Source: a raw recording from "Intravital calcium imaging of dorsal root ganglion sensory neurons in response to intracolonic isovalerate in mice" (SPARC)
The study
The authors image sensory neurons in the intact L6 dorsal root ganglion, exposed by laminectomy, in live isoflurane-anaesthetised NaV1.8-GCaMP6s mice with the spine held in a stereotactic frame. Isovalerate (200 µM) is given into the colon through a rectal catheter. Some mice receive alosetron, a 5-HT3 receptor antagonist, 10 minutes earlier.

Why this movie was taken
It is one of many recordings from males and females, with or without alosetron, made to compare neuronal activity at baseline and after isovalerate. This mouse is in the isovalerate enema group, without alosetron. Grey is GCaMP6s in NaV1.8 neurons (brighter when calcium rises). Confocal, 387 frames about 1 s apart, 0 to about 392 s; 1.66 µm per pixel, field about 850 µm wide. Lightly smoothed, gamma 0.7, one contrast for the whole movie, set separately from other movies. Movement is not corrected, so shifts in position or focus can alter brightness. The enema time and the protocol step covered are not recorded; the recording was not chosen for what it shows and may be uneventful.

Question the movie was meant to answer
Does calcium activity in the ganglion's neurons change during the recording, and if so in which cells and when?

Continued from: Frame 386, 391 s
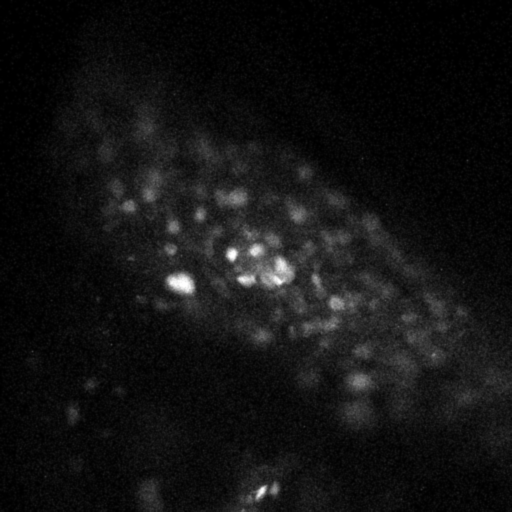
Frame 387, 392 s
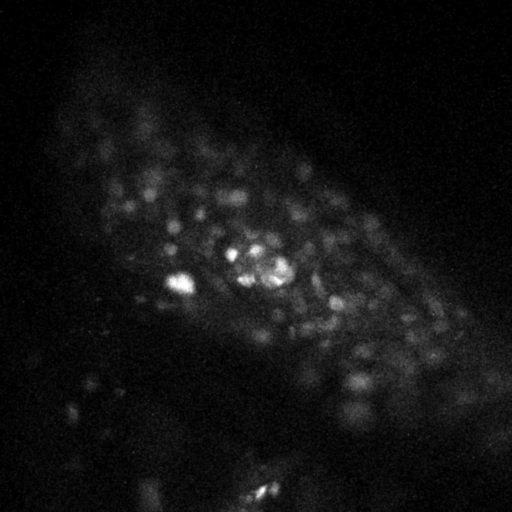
The last burst continues to wind down, and no further neuron clearly joins it in this final second. The soma between the cluster and the ganglion's edge that lit at 389 s loses part of its signal. The soma below the isolated cell also dims, and the adjoining pair above the cluster looks slightly weaker. Falling calcium after spiking stops would explain this, but one step cannot exclude a contribution from a small movement in depth. The central cluster and the large bright body stay bright, so their steady signal still cannot be read as firing, apart from the brief transients in one upper cluster member.

Over the whole recording, calcium changed briefly in a minority of neurons. One cell burst repeatedly, and two partly overlapping groups rose together: one at about 15, 161 and 386 s and weakly near 268 s, the other at about 53, 153 and 205 s and weakly near 255 and 297 s. Recurring membership suggests intermittent shared input, possibly visceral, alongside independent firing. No sustained recruitment appeared, and with the enema time unknown, isovalerate can be neither credited nor excluded as a trigger.

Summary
Sensory neurons in the L6 ganglion signal the body's interior and surface to the spinal cord. Spikes open calcium channels in the soma, GCaMP6s brightens, and the signal fades over seconds as pumps and mitochondria clear calcium. Isovalerate could reach colonic afferents through serotonin released by enterochromaffin cells, but that pathway is not visible here.

Most NaV1.8 neurons stayed at low calcium. Two partly overlapping groups recurred. One, an adjoining pair above the central cluster, a small neuron beside it, an edge neuron and a soma below the isolated cell, fired at about 15, 161–166 and 385–388 s and weakly at 266–271 s. The other, a soma bordering the cluster and far-end neurons, fired at about 53, 153 and 205 s, joined by a row of somata at 53 and 205 s, and weakly near 255 and 297 s. Each burst mostly cleared within about ten seconds; the last was still fading at the end. One neuron just inside the edge burst repeatedly from about 73 s, strongly until about 270 s and more weakly later. Others fired singly at intervals of tens of seconds: one edge neuron at 19, 66, 131, 175, 244 and 293 s, and an upper cluster member at 37, 75, 138, 197, 227, 311 and 375 s. The rest of the cluster stayed bright. Recruitment never became sustained or widespread.

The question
Partly answered. Calcium activity does change, in a minority of neurons and briefly. Of 33 neurons with clear transients, 9–11 started within about 5 s of each other near 15, 162, 204 and 387 s; shuffling the cells' timing gave 7 or fewer in 95% of trials, so these four bursts exceed chance. The 53 and 153 s episodes involve too few cells to pass that test alone, but repeat the same cells. There is no lasting step in activity at any time. A recording from a male given alosetron plus isovalerate shows similar group bursts, and three others show smaller or no clear ones, so such bursts are not special to the unblocked serotonin route. Whether isovalerate caused any of this cannot be answered without the enema time.

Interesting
1. Two overlapping groups of separated neurons recur, sometimes in full and sometimes in part, while members can also fire alone: one of the pair fired without the other at 209 s, and the row without the bordering soma at 303 s. This favours shared input of varying strength, such as visceral contractions, over tight local coupling. Confidence: high for recurrence, low for cause. Test: record colonic and bladder pressure during imaging, retrogradely label colonic afferents, and block gap junctions.

2. One neuron burst repeatedly while most others were quiet, then weakened. It may be intrinsically excitable, perhaps after surgical injury, or driven from one receptive field. Confidence: high for repeated activity, low for mechanism. Test: block the peripheral nerve, as lidocaine has been used to silence spontaneous firing in L4 (PMC11017743); bursting that persists would point to the ganglion itself.

3. The isolated round soma loses about two-thirds of its signal, mostly in the first 200 s, while most of the cluster changes little. Its calcium may be recovering from an initial load, but two other somata toward the same end fade out at about 60–75 s, so drift in depth probably contributes; local bleaching is also possible. Confidence: low. Test: co-express a calcium-insensitive fluorophore, take z-stacks, and add a membrane-damage dye.

